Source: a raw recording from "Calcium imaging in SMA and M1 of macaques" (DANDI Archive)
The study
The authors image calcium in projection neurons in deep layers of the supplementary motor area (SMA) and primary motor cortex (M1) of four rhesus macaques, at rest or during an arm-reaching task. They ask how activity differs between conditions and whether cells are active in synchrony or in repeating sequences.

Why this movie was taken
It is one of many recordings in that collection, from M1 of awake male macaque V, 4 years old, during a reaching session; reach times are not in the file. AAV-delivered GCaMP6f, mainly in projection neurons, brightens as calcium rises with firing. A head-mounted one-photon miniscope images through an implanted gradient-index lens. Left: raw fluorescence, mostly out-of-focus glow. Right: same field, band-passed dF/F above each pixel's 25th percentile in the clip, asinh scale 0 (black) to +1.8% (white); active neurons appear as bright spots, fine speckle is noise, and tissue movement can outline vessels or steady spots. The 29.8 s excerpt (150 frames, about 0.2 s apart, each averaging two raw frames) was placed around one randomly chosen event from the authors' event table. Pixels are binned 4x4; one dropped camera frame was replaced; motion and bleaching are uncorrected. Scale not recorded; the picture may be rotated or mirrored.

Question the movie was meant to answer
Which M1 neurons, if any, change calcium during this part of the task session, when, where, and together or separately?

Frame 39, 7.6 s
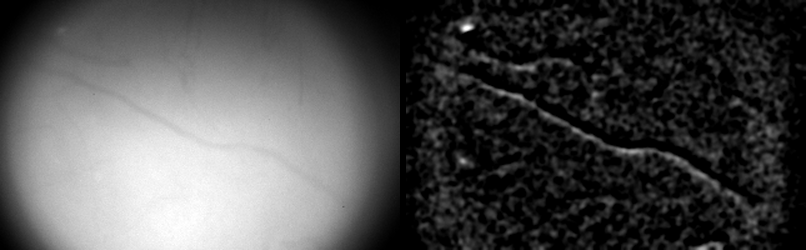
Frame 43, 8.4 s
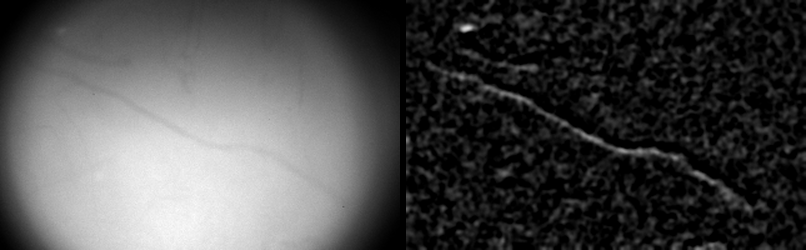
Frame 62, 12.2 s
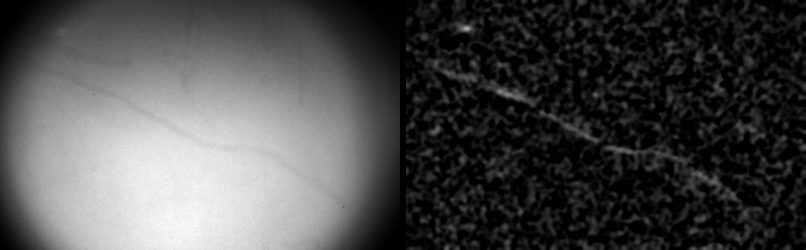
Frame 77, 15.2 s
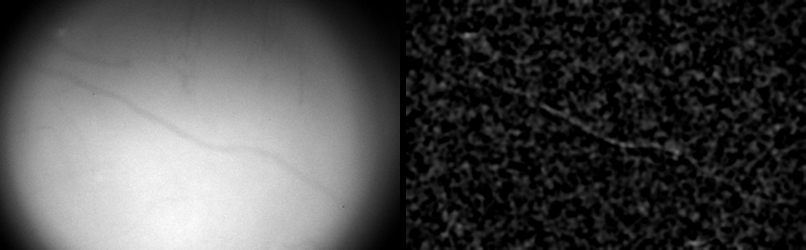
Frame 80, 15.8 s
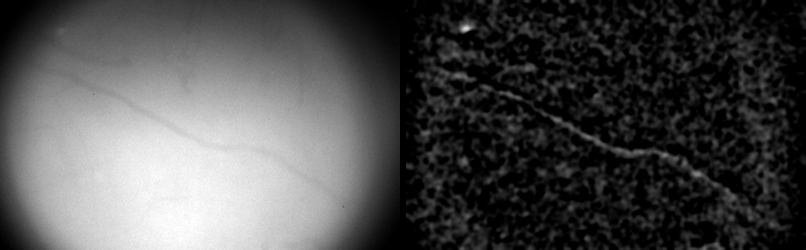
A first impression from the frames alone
One neuron is active on three consecutive cycles and leads the two large rises. This neuron peaks at 7.4 s, more weakly at 12.0 to 12.2 s, and at 15.6 s. These are successive cycles of the field rhythm, and it is then silent at 20.4, 24.6 and 29.0 s. At 7.4 and 15.6 s it peaks 0.2 s before the field-wide step, while vessel outlines are weak, so displacement is a poor explanation. A block of participation followed by dropout could mean tuning to target, trial type or engagement (inference). With only three events, chance is a real alternative.

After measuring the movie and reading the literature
One motor-cortex neuron flashes twice before field-wide brightenings
In a 30-second recording from a monkey's motor cortex, one small spot that is very probably a neuron brightened clearly twice, each time about 0.1 to 0.4 seconds before the whole picture brightened, and faintly a third time without leading, which chance can explain.

The needed test, alignment to reach times over the whole session, cannot be run: the file has no reach times and the clip lasts 30 s. The substitute, alignment to the field-wide rhythm with a free lag window, did not support the claim (p = 0.09-0.14 for two events, 0.23-0.48 for three).

The spot itself is real. Lower left of the long vessel it brightens at 7.4 and 15.6 s, and weakly at 12.0 s. After motion correction and division by its surround the peaks are 7.5, 5.8 and 3.0 robust SD, with footprints within 0.7 px. None of 399 other sites reaches the strong events; 16 of 399 reach the weak one if allowed to shift, so it is probable only. Tissue jumps come one frame after each strong peak, and frames with matched position and vessel contrast are dark. Depth movement could not be measured. I infer a neuron firing brief bursts.

The timing claim holds in part. The field brightens in sharp steps about every 4.4 s, at 3.2, 7.6, 15.8, 20.2, 24.6 and 29.0 s. The cell is active at 2 of these 6, reaching half-height 0.17 s and 0.31-0.40 s earlier, one to two frames; the first lead shrinks to about 0.1 s if the slow ramp counts as part of the field rise. At 12 s there is no step, and the cell follows the shallow hump by 0.11-0.17 s. So it leads at 2 of 3 events, and "three consecutive cycles" counts a cycle with no step. Three in a row out of seven would happen 14% of the time.

The lead does not repeat. In five other movies 1 of 51 events leads by 0.1-0.5 s, and none of eight in the same monkey's other session, though matching there is coarse and this cell could not be found.

Processing did not make the spot: it is in the raw panel. Averaging two frames does limit timing to 0.2 s, and the clip was placed around a known event, which favours seeing an active cell. The cause of the field steps is untested; they may be pooled calcium or partly movement.

The nearest opened paper is the source, PMC12192352, which reports reach- and direction-related M1 and SMA cells but aligns to the task only in monkeys Q and U. What is left as new is one cell's two bursts, unreplicated. Even a true lead would be expected of a motor neuron. Verdict: real spot, timing partly confirmed, meaning undetermined, low interest.

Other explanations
1. Lateral motion of a static bright spot. Against: jumps follow the spot peaks, matched frames are dark, registration leaves the trace unchanged. About 2%.
2. Axial motion or focus. Against: vessel contrast is unremarkable at frames 38 and 78-80. Depth cannot be measured directly. About 3%.
3. Noise. Rejected for the two strong events (0 of 399 shifted sites). For the weak event it remains possible (16 of 399 shifted sites).
4. False lead from dividing by the surround. Against: unsubtracted cell minus ring at frames 37-40 is about 2.8, 5.2, 3.8, 2.8, and the lead holds in nine ROI choices. For: the field's slow ramp starts at or before the cell, so the lead is over the fast step, and its size at 7.4 s depends on the baseline.
5. Field step not neural (movement, optics or haemodynamics). Not excluded: steps of roughly 1.4-3.1% are nearly proportional at edge and centre and often come with a displacement jump.
6. Processing or excerpting. Pairs of raw frames were averaged, so timing is limited to 0.2 s and the leads are one to two frames. Averaging cannot create a local spot. The spot is in the left panel too, so the band-pass and 25th-percentile baseline of the right panel did not make it. The replaced frame is probably near frames 97-98 (the one unusually small frame difference), far from the events. The clip was placed around an event from the authors' table, so finding an active cell is favoured by selection.
7. Target or trial-type tuning. Not testable.

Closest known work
Nearest opened paper: PMC12192352 (same dataset). Same: M1 cells with reach-related, sometimes direction-related transients. Differs: averaged over trials, task alignment in other monkeys, no lead over the field. What is left as new is only an unreplicated description of one cell's two bursts against the field rhythm in one monkey V clip.

- PMC8211867 (opened by keyword): macaque motor cortex two-photon imaging during reaching; 31% of ROIs direction-tuned in movement, decoding diverges about 100 ms before movement onset. Same: pre-movement calcium change. Differs: dendrites, many trials.
- PMC8329299 (opened): commentary reporting Bollimunta et al. 2021, miniscope in macaque PMd, about 75% reach-related and about 30% direction-selective. Same method; different area.
- PMC5951821 (opened by keyword): marmoset motor cortex, single-trial traces aligned to cursor onset. Differs: two-photon imaging with known movement times.
- PMC6338468 (opened by keyword): one-photon striatal interneurons in mice, where the surround begins to rise about 2 s before the soma. Soma-versus-neuropil timing is a known measurement; the order here is reversed in two events and not in the third.
- PMC9620742 (not opened, abstract only): mouse layer 5B, a minority of movement-specific cells.

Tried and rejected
- Off-the-shelf phase-correlation registration failed on a library argument; replaced by a gradient-based one.
- Lateral motion, vessel contrast and field level as sources of the spot: no relation.
- My first null for the weak event (0 of 391) left out the other active source and did not let sites shift; corrected to 1 of 399 and 16 of 399.
- My first alignment p values (0.027, 0.0065) used a window picked afterwards; with a free window they are 0.14 and 0.09.
- Registering rec_16120191 to this movie: best match at zero shift (r 0.71), which I take to be the fixed illumination edge rather than tissue; not used.
- Lead as a general property of imaged cells: 1 of 50 and 1 of 51 events in other movies. Field peaks there are broader and matching is coarse.

